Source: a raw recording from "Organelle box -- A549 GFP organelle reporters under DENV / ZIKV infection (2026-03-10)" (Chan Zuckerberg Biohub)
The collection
Live human lung adenocarcinoma A549 cells, each well carrying one GFP-tagged organelle marker, were imaged in 3D every 6 h on a spinning-disk confocal in two uninfected wells, one Dengue-virus well and one Zika-virus well. It allows organelle markers and cell shape to be compared with and without infection.
This movie: one field of uninfected control well B3, one of 31 uninfected fields (wells A3 and B3) with this marker. Left, GFP-tagged ACTB, a marker for the actin cytoskeleton, as the archive's maximum projection; right, label-free phase reconstructed from brightfield, one plane. Four frames at 0, 6, 12 and 18 h after the first frame; 0.353 µm per pixel. No virus was added to this well; in infected wells filming began a few hours after virus addition. Limits: cells can move, divide or detach unseen between frames; the projection may not span the whole cell depth; GFP is shown at gamma 0.7 with fixed contrast and the brightest parts can saturate; bleaching, drift and focus are uncorrected; there is no separate nuclear or infection channel; fields of one well may overlap. The field was not chosen for any event.

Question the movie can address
In uninfected cells, what do the GFP-ACTB signal, cell shape and cell number do over 18 h, as a baseline for the infected wells?

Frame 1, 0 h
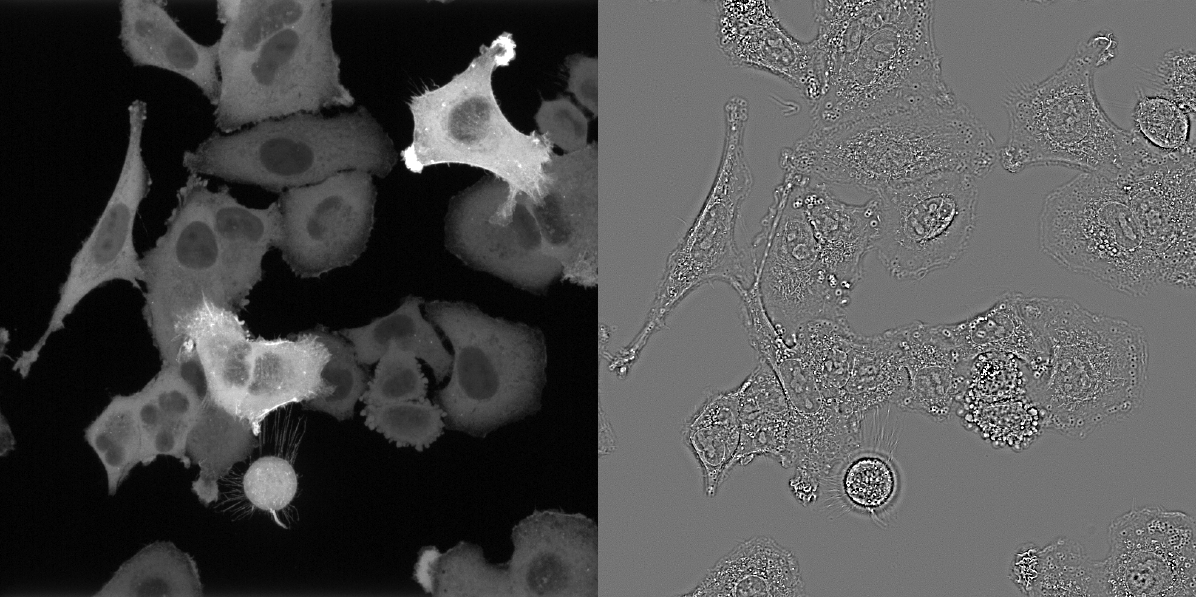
These A549 lung carcinoma cells continually rebuild their actin cytoskeleton: monomers assemble into filaments that push out lamellipodia and filopodia, form a contractile cortex and anchor the cell at adhesions. GFP-ACTB reports both the soluble pool and filaments, so the even cytoplasmic haze around darker nuclei is probably largely unpolymerised actin, while bright spikes, ruffles and edges mark filament-rich or thicker regions. Without virus, the series asks how much shape, actin signal and cell number vary on their own, the baseline for judging Dengue and Zika effects.

The culture is now subconfluent: about 28 flat, spread cells cover some 45% of the field in loose islands. One spindle-shaped cell stretches out long processes, probably while migrating. Tagged-actin levels differ about threefold between neighbours: three spread cells far outshine the rest and show spiky or ruffled margins, likely reflecting unequal expression. Below the central pair, a cell as bright as they are has rounded into a sphere about 19 µm across, still tethered by many fine retraction fibres, and no dark nucleus is visible; this fits mitotic rounding, although chromosomes are unlabelled and detachment is possible. Some cells in the lower-left island contain lobed or multiple nuclei. Two adjoining cells in the central-right island are packed with granules in phase and have knobbly margins, yet keep intact nuclei; they may be stressed or simply loaded with lipid. Unusual-looking cells therefore occur here without infection.

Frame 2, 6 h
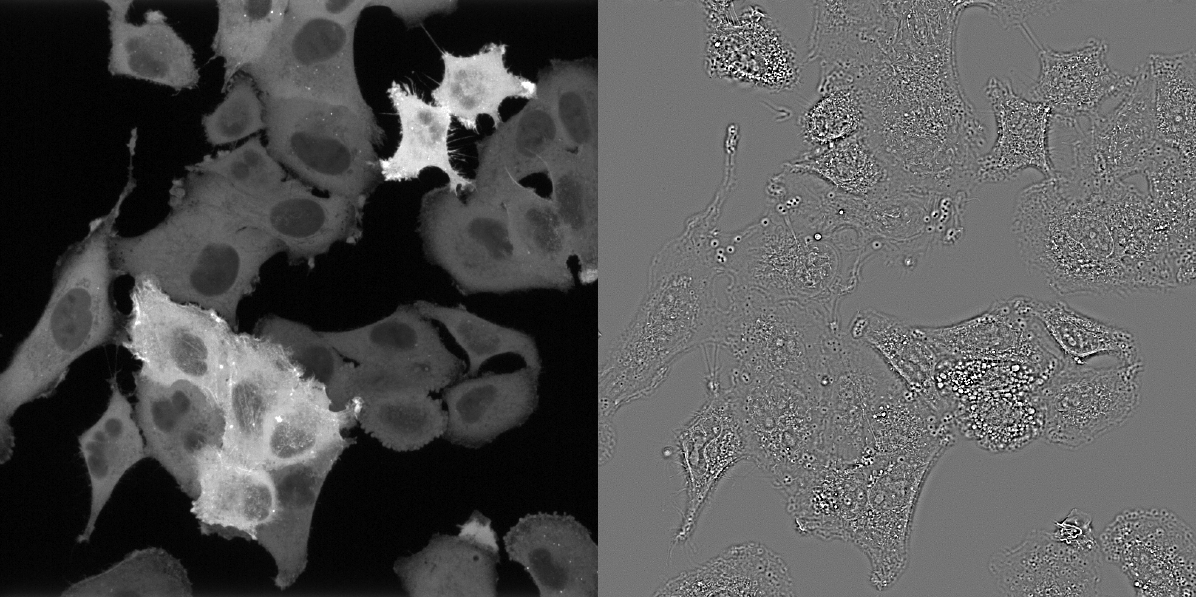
Over these six hours the cells kept dividing and moving, and both could raise the number of strongly GFP-ACTB-positive cells without any change in expression. Two smaller bright cells, joined by fine fibres, now sit where one large bright cell was, so they are probably its daughters. The rounded cell is gone, and the central bright pair has become four spread cells. Because the rounded cell was as bright as the pair, its division alone, followed by respreading and rejoining, would give four; this supports the mitotic reading, though neither division was caught and the exact lineage is uncertain. In the upper island two small, compact cells have also appeared, perhaps another pair of daughters, but I cannot trace their origin. The field now holds roughly 33 cells.

The spindle cell has widened and moved its nucleus about 35 µm away from one former tip, trailing a thin tail, as expected when rear adhesions release late. One cell with several nuclear lobes has narrowed its contact with its island to a single corner, while fine fibres link it to the spindle cell. Straight filaments cross some bright nuclei, probably stress fibres stretched over or under them. The two granular cells remain attached and spread, which argues against imminent death.

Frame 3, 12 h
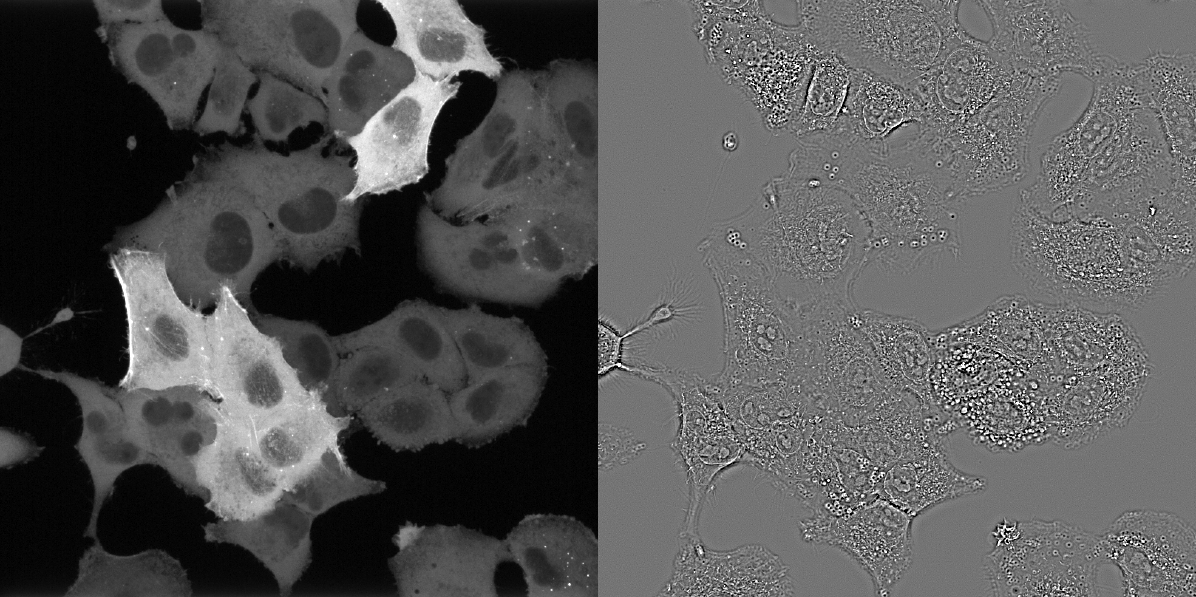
The cells now mainly respread and tighten contacts; their number barely changes, at about 34. The two probable daughters have lost their fibre-fringed, spiky outline; they have flattened against the upper island and now show smoother, concave edges lined with GFP-ACTB, as expected when peripheral actin bundles carry tension between adhesions. That strengthens the post-mitotic reading. The lower bright group still has four cells, but its ruffled front has given way to straighter borders and pointed corners.

The central-right island, including both granular cells, has closed its internal gaps into a compact sheet with a rounded outline, probably through renewed cell–cell adhesion. The multilobed cell has broadened its contact with its neighbour again, so its partial separation was reversible. The spindle cell has largely left the field; a contracted, rounded body at the edge, with one process ending in a fan of fine fibres, may be it. The multilobed cell reaches a process to this body, much as fine fibres joined it to the spindle cell at 6 h, which supports that identity.

Below the bright group, two dim cells occupy the place of one, by division or by uncovering. Multinucleate cells persist without obvious collapse. Bright GFP puncta have become clearly more common in some dim cells, mainly in the upper-right island and a lower-right cell, perhaps actin or tagged protein on endosomes or lysosomes.

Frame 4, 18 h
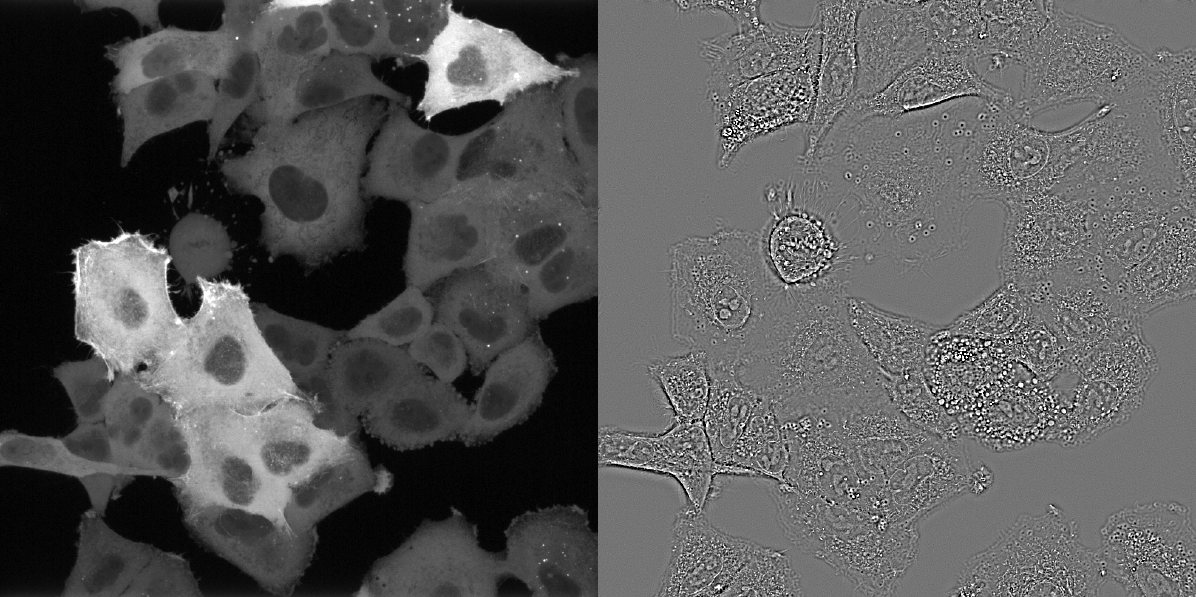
One of the two large, dim central cells has probably entered mitosis. Where it lay flat, a sphere about 20 µm across now sits among retraction fibres and small fragments left on the substrate, with no round nucleus and a short dark bar, about 8 by 2 µm, at its centre; phase shows a row of dense material along the same line. The bar fits a metaphase plate excluding GFP-ACTB, stronger evidence for mitosis than the first rounded cell gave. Its tagged-actin signal stays as dim as before, so rounding alone does not make a cell bright. Its partner stays spread; dark threads in its thin cytoplasm are probably mitochondria displacing soluble actin.

The four bright cells persist, but the outermost has regained a ruffled, filament-rich margin, so their straighter borders at 12 h were temporary. Only one of the probable daughters remains clearly in view; the other, which touched the upper edge at 12 h, has probably left, and a bright sliver at that edge could be it or a newcomer.

The two right-hand islands have merged. Where one cell lay between them, two small adjoining cells now have nuclei of about 70 µm² each, half the earlier 130 µm², so they are probably its daughters. At the opposite edge a long cell, perhaps the contracted one respread, throws a thin process across the crowded multilobed island. The granular pair and multinucleate cells persist. Roughly 39 cells now cover about 64% of the field, through division mixed with migration.

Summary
A549 cells keep rebuilding their actin: filaments push out ruffles, bear tension at concave edges, and form the cortex that rounds cells for division. GFP-ACTB reports filaments plus soluble actin, so its haze does not measure polymerisation. At 0 h the cells formed loose islands, with one bright rounded cell tethered by retraction fibres. By 6 h that cell was gone, the central bright pair had become four spread cells, as one division of the rounded cell would give, and two smaller bright cells had replaced a large one above, probably its daughters. By 12 h several margins were smoother and islands more compact, and a multilobed cell had regained broad contact with its neighbour. By 18 h the right-hand islands had merged, two small cells with half-sized nuclei had replaced one between them, an outer bright cell had regained a ruffled edge, and a large flat cell had rounded with a dark central bar, probably at metaphase. The culture therefore stayed active and proliferative, with reversible changes in edges and contacts. No division was caught between its start and finish.

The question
Largely answered for this field. Brightness differs about threefold between neighbouring cells but little over time: the median signal of dim cells changes by less than a tenth over 18 h. The field's total GFP-ACTB does rise, by about 40%, but mainly because cells cover more of it, from about 45% to 64%. Very few pixels saturate, though slight bleaching cannot be excluded. Shape varies strongly: rounding (0 and 18 h, with a contracted body at the edge at 12 h), spiky or ruffled edges (0, 6 and 18 h), and smoother edges and tighter contacts (12 h). Cell number rises from about 28 to 33, 34 and 39, give or take a few because overlapping and multinucleate cells are hard to separate, and migration across the borders contributes. No death is evident, though unseen detachment remains possible. Two other uninfected fields, one in each well, also gained cover (46 to 60% and 40 to 59%). One field cannot set the normal range; the 31 control fields could, after checking for overlap.

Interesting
High GFP-ACTB may be inherited. Four bright cells at 0 h, one of them rounded, are followed by six at 6 h, and the central four stay bright through 18 h. This could reflect stable clonal differences in tagged-allele number or expression. Confidence is moderate; imaging every 10 minutes and sorting then regrowing bright and dim cells would test it.

The two granular cells in the right-hand island stay attached for 18 h, with intact nuclei in GFP at 0, 12 and 18 h. Their granules could be lipid droplets, lamellar bodies or vacuoles; A549 cells can accumulate lipid droplets and later multilamellar bodies in long-term culture (PMC5085087). Granularity alone is therefore a poor sign of viral damage. Persistence is fairly certain, identity is not; neutral-lipid, LysoTracker and viability dyes would help.

Small GFP puncta become commoner in some dim cells, with the most obvious ones rising from about 5 at 0 h to 12, 34 and 41, first mainly in the upper-right island and a lower-right cell. They could be actin on endosomes, tagged protein in lysosomes, or autofluorescence. The image does not sharpen over time, so focus alone is an unlikely cause, but other uninfected fields show no consistent rise. Confidence that they increase here is moderate, and in their identity low. Phalloidin, endosome and lysosome markers, plus untagged cells, would separate these.

